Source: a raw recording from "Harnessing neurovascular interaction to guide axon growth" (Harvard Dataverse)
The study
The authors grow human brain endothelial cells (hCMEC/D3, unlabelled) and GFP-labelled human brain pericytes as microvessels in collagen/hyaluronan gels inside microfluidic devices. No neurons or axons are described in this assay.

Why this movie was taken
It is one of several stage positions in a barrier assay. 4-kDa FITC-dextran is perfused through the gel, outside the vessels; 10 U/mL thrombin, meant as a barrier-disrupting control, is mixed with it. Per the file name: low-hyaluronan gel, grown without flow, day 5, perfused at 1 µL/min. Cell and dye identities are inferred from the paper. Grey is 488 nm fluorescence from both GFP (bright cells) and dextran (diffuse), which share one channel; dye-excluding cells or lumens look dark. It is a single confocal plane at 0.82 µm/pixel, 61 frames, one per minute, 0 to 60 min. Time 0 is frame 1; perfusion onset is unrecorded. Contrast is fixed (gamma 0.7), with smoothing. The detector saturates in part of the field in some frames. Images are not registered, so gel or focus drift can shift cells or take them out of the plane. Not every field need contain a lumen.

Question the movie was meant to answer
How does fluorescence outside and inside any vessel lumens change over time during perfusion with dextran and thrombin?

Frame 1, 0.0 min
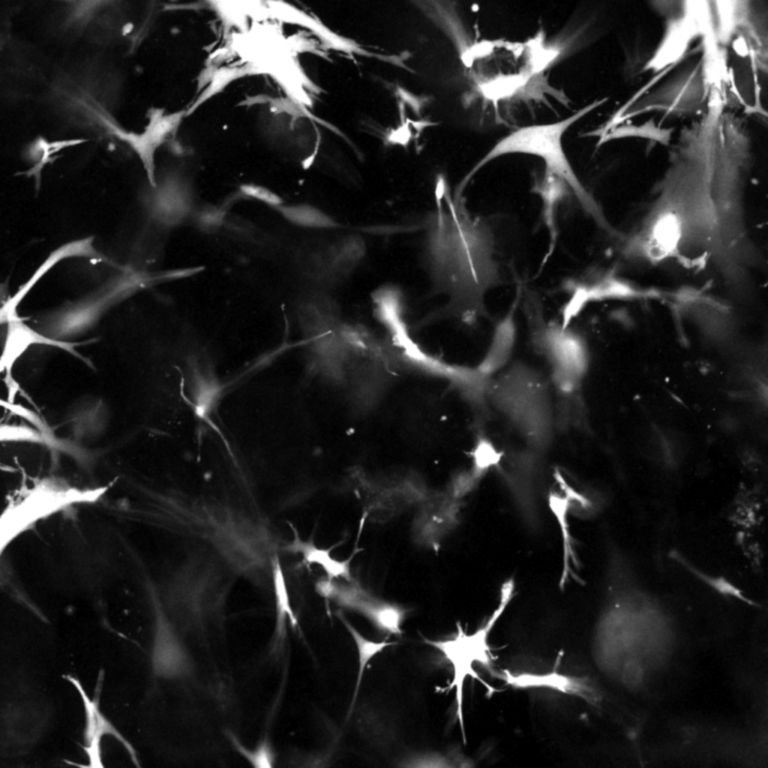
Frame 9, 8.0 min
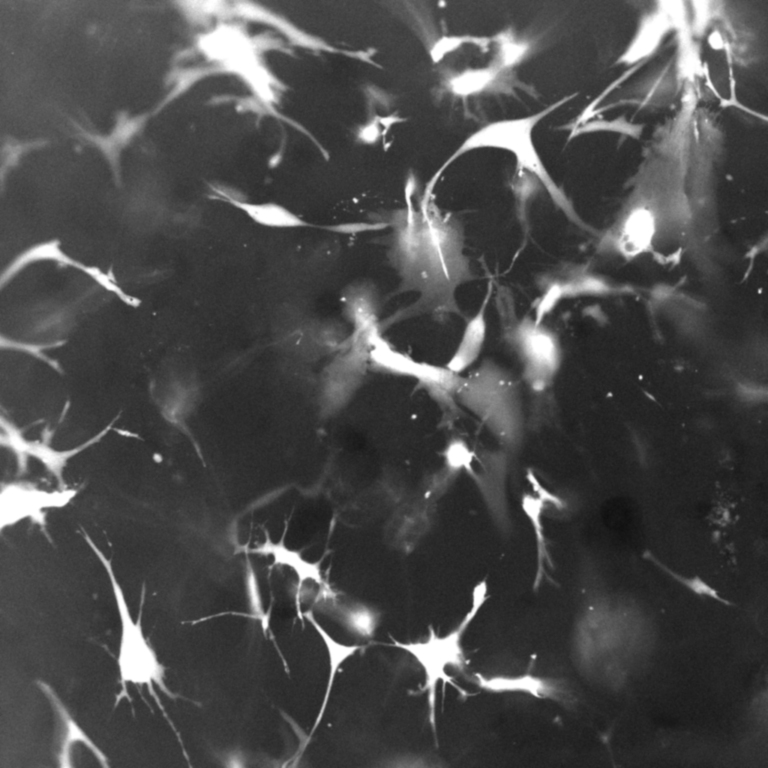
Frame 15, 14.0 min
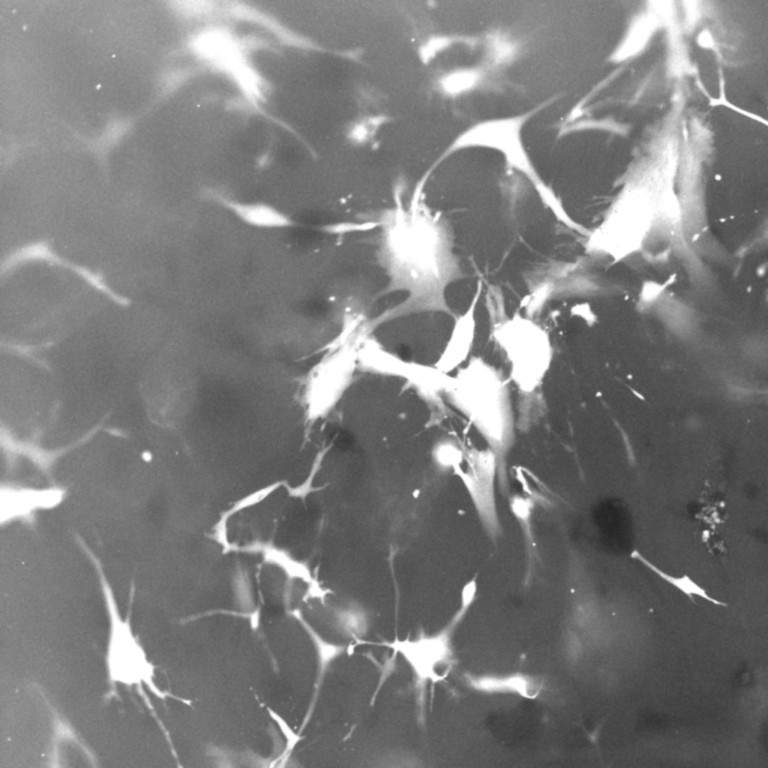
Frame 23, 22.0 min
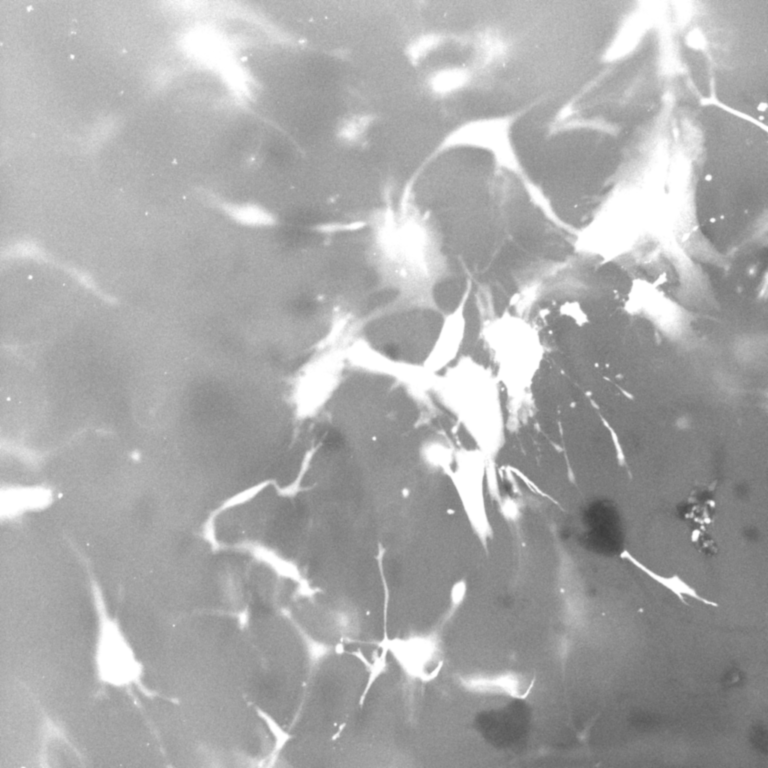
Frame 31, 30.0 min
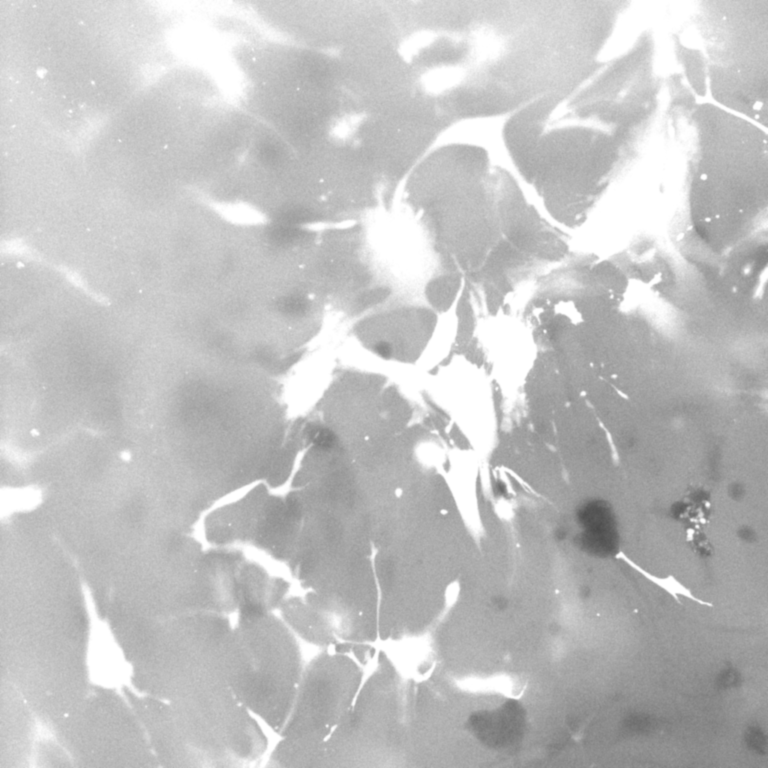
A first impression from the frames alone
The ring-shaped pericyte may encircle an unlabelled body, a candidate mural-cell wrap. Seen: at 0 min a GFP pericyte forms a nearly closed ring. It drifts left with its neighbours. From about 46 min, as its GFP is lost against bright dextran, a dark, short, apparently segmented bar appears at the same place and is sharp by 53-60 min. The notes mention the ring only at the start and do not link it to this bar. Inference: the pericyte could be wrapped around an endothelial cell or a short cord, which would make this the best local candidate for mural coverage. Alternatives: two cells stacked in depth, or a dye-excluding part of the pericyte itself that looks dark once dextran outshines its GFP.

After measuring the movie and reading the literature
Dark body inside a ring-shaped pericyte, wrapping unproven
In one cell in one movie, a dark, dye-excluding body lines up with the hole of a green ring-shaped support cell, but it grows clearest as that green cell drifts out of focus, so the movie cannot show whether the cell wraps it or only lies over or under it.

The tests that would decide this finding, a z-stack and an endothelial stain, cannot be made on a single-plane movie where GFP and dextran share a channel. What follows concerns one cell in one movie.

A brain pericyte that wraps endothelium could look like a ring in one confocal plane. The first reader saw such a ring and, later, a dark bar where it had been. That spatial link holds. Registered on two neighbouring pericytes, 81% of the bar falls in the first-frame aperture and fills 84% of it. Random placement of the outline does as well in 1.5-2.9% of positions over four thresholds. The cell was chosen because it looked this way, so the figure is suggestive only.

The reported timing is wrong. The hole starts brighter than the gel, equals it by about 20-28 min and is darker from about 32 min, before the background clips. Thus a dye-excluding body in or near the ring's depth is the likely cause, not saturation of the rim alone.

Depth is where encirclement weakens. The ring's own fine spikes match their early pattern at 0.73 at frames 33-37 and 0.27 at frame 61, while the hole deepens from -0.045 to -0.31. Neighbouring pericytes leave focus too, and the bar edge sharpens. Several measurements limit this: dextran is still rising, late frames clip, early bar sharpness includes the ring edge, and two of four comparison dark bodies lost sharpness late. A depth offset is therefore favoured, not proved. A cup, a strap or two stacked cells could all give these frames, and a single plane followed through drift could itself create the appearance of something inside a ring.

Other cells do not settle it. Of two closed loops found by eye in six movies, one has a dark body; the field07 loop stays close to the gel. An automatic census missed the ring itself, so it is no evidence of absence. Pericyte strips do lie against dark bodies, but across this field 26 of 56 dark bodies meet GFP in projection, 46% against 41% by chance. GFP-bright pixels seldom turn dark, but one shifted control did as well, so the pericyte's own dim part remains a rival.

The paper does not describe this cell in the passages read. Pericyte wrapping of identified endothelium in gels is already published (PMC11984840; PMC11219904 for recruitment). I conclude that alignment is confirmed for one ring, contact and encirclement are untested, and a true wrap would be one unmarked example of known behaviour.

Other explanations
1) Partial wrap or cup around an endothelial body or short cord (about 25%). For: tight alignment, dim GFP web across the hole at f1, hole darker than the gel at f33-45 while the ring is still partly recognisable. Against: ring and body are not best seen together; 13% of the bar is on the ring footprint; contact in projection between dark bodies and GFP is 26 of 56, 46%, against 41% by random shift, 90% range 32-50%. 2) Dye-excluding part of the pericyte itself (about 12%). For: weak GFP (0.10) in the hole at f1. Against, weakly: only 6% of GFP-bright pixels of f41 are dark at f61, against 12% of all pixels, but one of four shifted controls gave the same 6% (others 10-14%), and dim parts were not tested. 3) Display or saturation effect only (about 3%). Against: hole below unclipped background f33-45; linear 0.58 in the bar's middle at f61. 4) Ordinary dye-filled hole: unlikely, since it should not fall below the gel; the field07 loop stays within 1% of it.

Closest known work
Nearest opened: PMC11984840 (passages): pericytes lie on and wrap endothelial vessels in microfluidic gels, with shared basement membrane by electron microscopy. Same: 3D chip co-culture and the proposed contact. Differs: endothelium identified there, not here. PMC11219904 (opened, passages): GFP human brain pericytes recruit to CD31-stained tubes in 3D collagen; closest cell system. PMC12321763 (opened, passages): review including ensheathing pericytes. PMC9989888 (opened, passages): review of gel co-culture models. PMC3877341, PMC9441561 (search abstracts only): pericyte recruitment to tubes. Left as new: nothing established; at most one unmarked example of a ring shape around a single body.

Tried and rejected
Automatic aperture masks failed at the faint part of the rim; a hand outline was used. Late tracking on the ring patch was set aside as circular, since the dark hole helps drive it. My first report said the ring's late focus could not be measured; its unsaturated spikes allowed it. My impression that the ring refocuses at f41-45 was by eye: the spike match peaks at f33-37, and spike contrast shows no matching rise (0.032 at f29, 0.027 at f37), so the refocus is weak. The hole census failed its positive control. No second view of the ring: field07 and field08 gave no match (best 0.49, against 0.92 for field05). Dark-body contact with GFP was not above chance.

